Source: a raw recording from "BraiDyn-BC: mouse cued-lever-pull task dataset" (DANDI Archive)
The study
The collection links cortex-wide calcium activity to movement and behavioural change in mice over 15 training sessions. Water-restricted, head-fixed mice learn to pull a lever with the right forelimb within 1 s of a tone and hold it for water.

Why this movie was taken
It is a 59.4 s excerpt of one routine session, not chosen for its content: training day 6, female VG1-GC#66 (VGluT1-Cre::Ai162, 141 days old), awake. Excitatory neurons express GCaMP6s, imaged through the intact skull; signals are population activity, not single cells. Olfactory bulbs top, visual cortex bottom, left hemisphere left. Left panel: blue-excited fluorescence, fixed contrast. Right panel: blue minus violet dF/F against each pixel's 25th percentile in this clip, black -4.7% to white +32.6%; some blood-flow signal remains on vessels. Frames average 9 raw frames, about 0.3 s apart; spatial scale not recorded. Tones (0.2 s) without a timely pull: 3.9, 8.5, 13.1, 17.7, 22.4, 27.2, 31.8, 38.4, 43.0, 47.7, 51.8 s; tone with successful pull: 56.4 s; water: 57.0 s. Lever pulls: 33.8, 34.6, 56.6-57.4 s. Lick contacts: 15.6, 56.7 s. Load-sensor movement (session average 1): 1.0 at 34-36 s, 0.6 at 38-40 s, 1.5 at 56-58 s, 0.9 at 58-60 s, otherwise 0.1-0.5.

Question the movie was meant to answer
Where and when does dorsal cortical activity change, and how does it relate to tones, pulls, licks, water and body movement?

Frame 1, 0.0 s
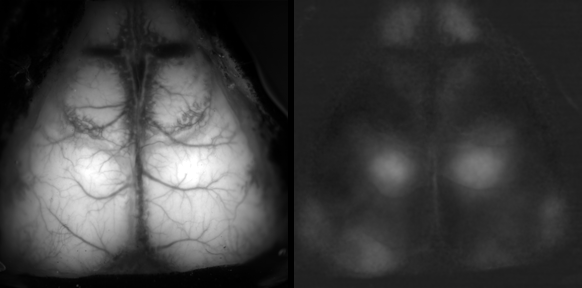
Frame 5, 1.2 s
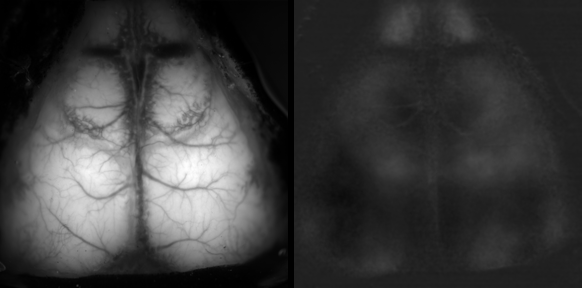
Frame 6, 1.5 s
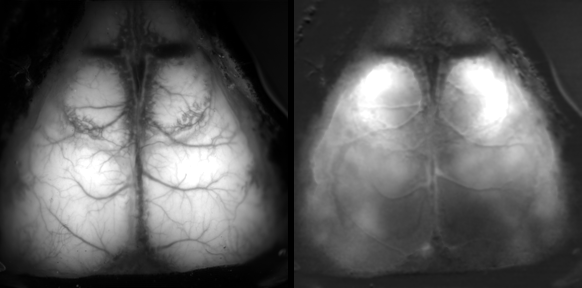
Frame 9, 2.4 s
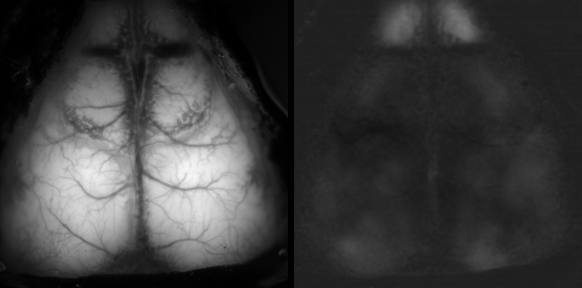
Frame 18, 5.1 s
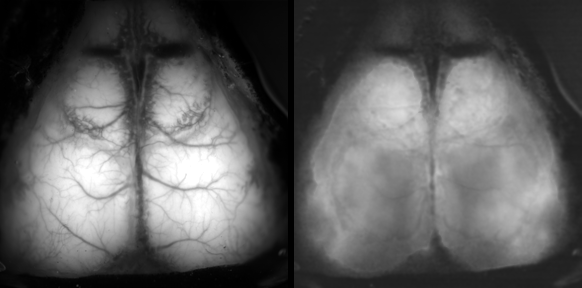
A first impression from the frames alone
A slow state shared by olfactory bulbs and midline vessels may predict whether events are front-led or back-led. The bulbs are low and the midline vessels dark at 8.4-11.7, 27.0-28.8 and 45.6-48.6 s, and these epochs contain many of the posterior-dominated events and medial-parietal exclusions. The bulbs and/or midline vessels are bright around 35.4-40.5 and 57.6-59.4 s, near pulls and movement. The frontal-dominated events at 1.5 and 33.9 s occur with bright vessel outlines rather than low bulbs and dark vessels. The notes tested fast opposition between bulb and cortex and found little, but not a slow state lasting several seconds. Inference: arousal, respiration and vascular tone could vary together and bias event topography. Exceptions exist: at 41.1 s vessels are bright but both poles fire, and at 13.5 s vessels are dark while the bulbs are weakly raised.

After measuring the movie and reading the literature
Smell bulbs track movement, not cortical event type
In this one-minute clip the mouse's olfactory bulbs and midline blood vessels brighten and dim together over several seconds, but the match over the whole clip did not repeat in any of five others and did not foretell whether bursts of cortical activity were front- or back-led; what repeated in all six clips is that the bulb signal is higher when the body moves.

What could not be tested comes first: pupil, breathing and the full session are not in these files, and the event-prediction test came out against the proposal.

The reader proposed that bulbs and midline vessels share a slow state that tilts cortical events to front or back. The sharing is real in this clip: the vessel signal, given adjacent cortex, follows the bulbs at r 0.66, or 0.78 below 0.2 Hz, beyond surrogates and in both halves. The quoted epochs are right. Over whole clips it repeats in 0 of 5 other movies, two from this mouse.

The bias is not supported. Across 19 events, bulb and vessel level beforehand do not predict front-minus-back rise (rho 0.22, -0.11). Measures that overlap the events favour the reader here (slow r 0.68; event rho 0.60), and isolated tests do elsewhere (0.71 on day 14, 0.80 in another mouse), but signs are mixed and the pooled pre-event bulb relation is opposite (-0.32). The most back-led rise, near 39 s, occurs with raised bulbs and bright vessels.

What repeats is simpler: in 6 of 6 movies, from 4 mice, bulbs are brighter when the load sensor reports movement (rho 0.45-0.76), highest at zero lag. It holds in raw blue fluorescence and exceeds all 29 circular shifts in each movie; after removing global cortex and image motion it is 0.41-0.65 in five movies but only 0.13 in the day-14 clip. A medial-parietal region also gains on the poles with movement, significantly in 5 of 6, and in still bins of the main movie its bulb relation is 0.07. So the 'exclusion' probably reflects stillness; hindlimb/trunk identity is inferred.

Movement does not explain the bulb-vessel match here. It persists in still bins (0.76, n 24) and after partialling load (0.71). In still bins, day 14 of this mouse agrees (0.83, n 8), but day 8 (-0.38) and two other mice (0.24, -0.04) do not. Chance in a short excerpt or an unmeasured arousal/breathing state both remain open.

The nearest result is the dataset paper's statement that bulb traces match pupil dilation. Sniff-locked bulb output, respiration-linked oxygenation, venous change at locomotion and regional arousal coupling are also published. Processing matters: 59.4 s holds few slow cycles, averaging hides breathing, and dim-pixel damping prevents separating bulb calcium from blood signal. I would not pursue event prediction on this evidence; the bulb-vessel match needs whole sessions with pupil video.

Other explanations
1. Chance alignment of two slow signals, noticed after the fact, for the vessel match (about 40%). For: few independent slow swings; 0 of 5 repeat; the rest movie is opposite. Against: surrogate p 0.003, both halves hold, and still bins of one other clip of this mouse agree.
2. An unmeasured arousal/breathing/face-movement state coupling bulb and vessel while still (about 25%). For: still-bin rho 0.76 in main and 0.83 in day 14. Against: -0.38 in day 8 of the same mouse, 0.24 and -0.04 in two other mice. Needs pupil and face video.
3. Vascular or optical residue in dim pixels rather than bulb calcium (about 15% for a large part). For: vessel residue tracks the estimated violet signal (r 0.96). Limit: right/blue slope falls from 0.9-1.07 in bright to 0.39-0.70 in dim pixels in 3 of 3 movies, as display damping predicts, so bulb violet cannot be recovered.
4. The reader's idea that the slow state biases front-led or back-led events (about 6%). For: main slow r 0.68 and absolute-amplitude rho 0.60; slow vessel versus baselined front-minus-back rho 0.71 (p 0.004, 14 events) in day 14, and combined state rho 0.80 (p 0.010, 9 events) in mouse #53; pooled other-movie combined rho 0.23 (p 0.06). Against: main pre-event tests null, mixed signs, pooled pre-event OB opposite (rho -0.32, p 0.008, 69 events). None is corrected for multiple tests.
5. Brain motion: unlikely as main cause, but load and image motion correlate 0.32 in main, and frames 6 and 165 show skull-margin relief with -0.23 and +0.26 px shifts, so vessel outlines at 1.5 s may be partly motion.

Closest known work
Nearest: PMC12307678 (opened, passages), same dataset: bulb activity matches pupil. What is left as new is only the one-clip bulb-vessel match.
PMC11931294 (opened, passages): locomotion evokes early haemoglobin decrease in midline draining and meningeal veins. Differs: no bulb, no calcium.
PMC4181491 (opened, abstract only exists): most dural vessels constrict in locomotion.
PMC6893036 (opened, passages): locomotion and respiration raise oxygenation in cortex and bulb. Differs: oxygen, not calcium.
PMC11209646 (opened, passages): arousal couples to voltage and haemodynamics with regional differences, including medial/limb somatosensory cortex. Differs: no bulb or event prediction.
PMC3610170 (opened, passages): awake mitral/tufted population calcium follows sniff timing.
PMC5883328 (not opened, abstract): arousal effects differ between sensory areas.

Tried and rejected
Vessel-minus-cortex contrast (dips with every global event; replaced by regression on adjacent cortex); violet reconstruction (invalidated in bulbs by damping); motion as cause; lagged vessel response (day 14 r 0.79 at 6.3 s, day 8 0.32 at 6.6 s; the first coincides with one pull-and-water vessel surge near 9 s). That surge shows the vessel measure detects a large change. Movement as explanation of the vessel match: weakened by still-bin test. Not runnable: pupil, respiration, whole session. Excerpting and processing: each clip is 59.4 s, so slow correlations have few independent samples and a chance match in one excerpt is plausible; 9-frame averaging hides breathing and heartbeat and could alias or smooth them; dim-pixel damping scales bulb amplitude but cannot by itself create its time course, since raw blue shows the same load relation; imperfect violet subtraction could create or inflate vessel signals.

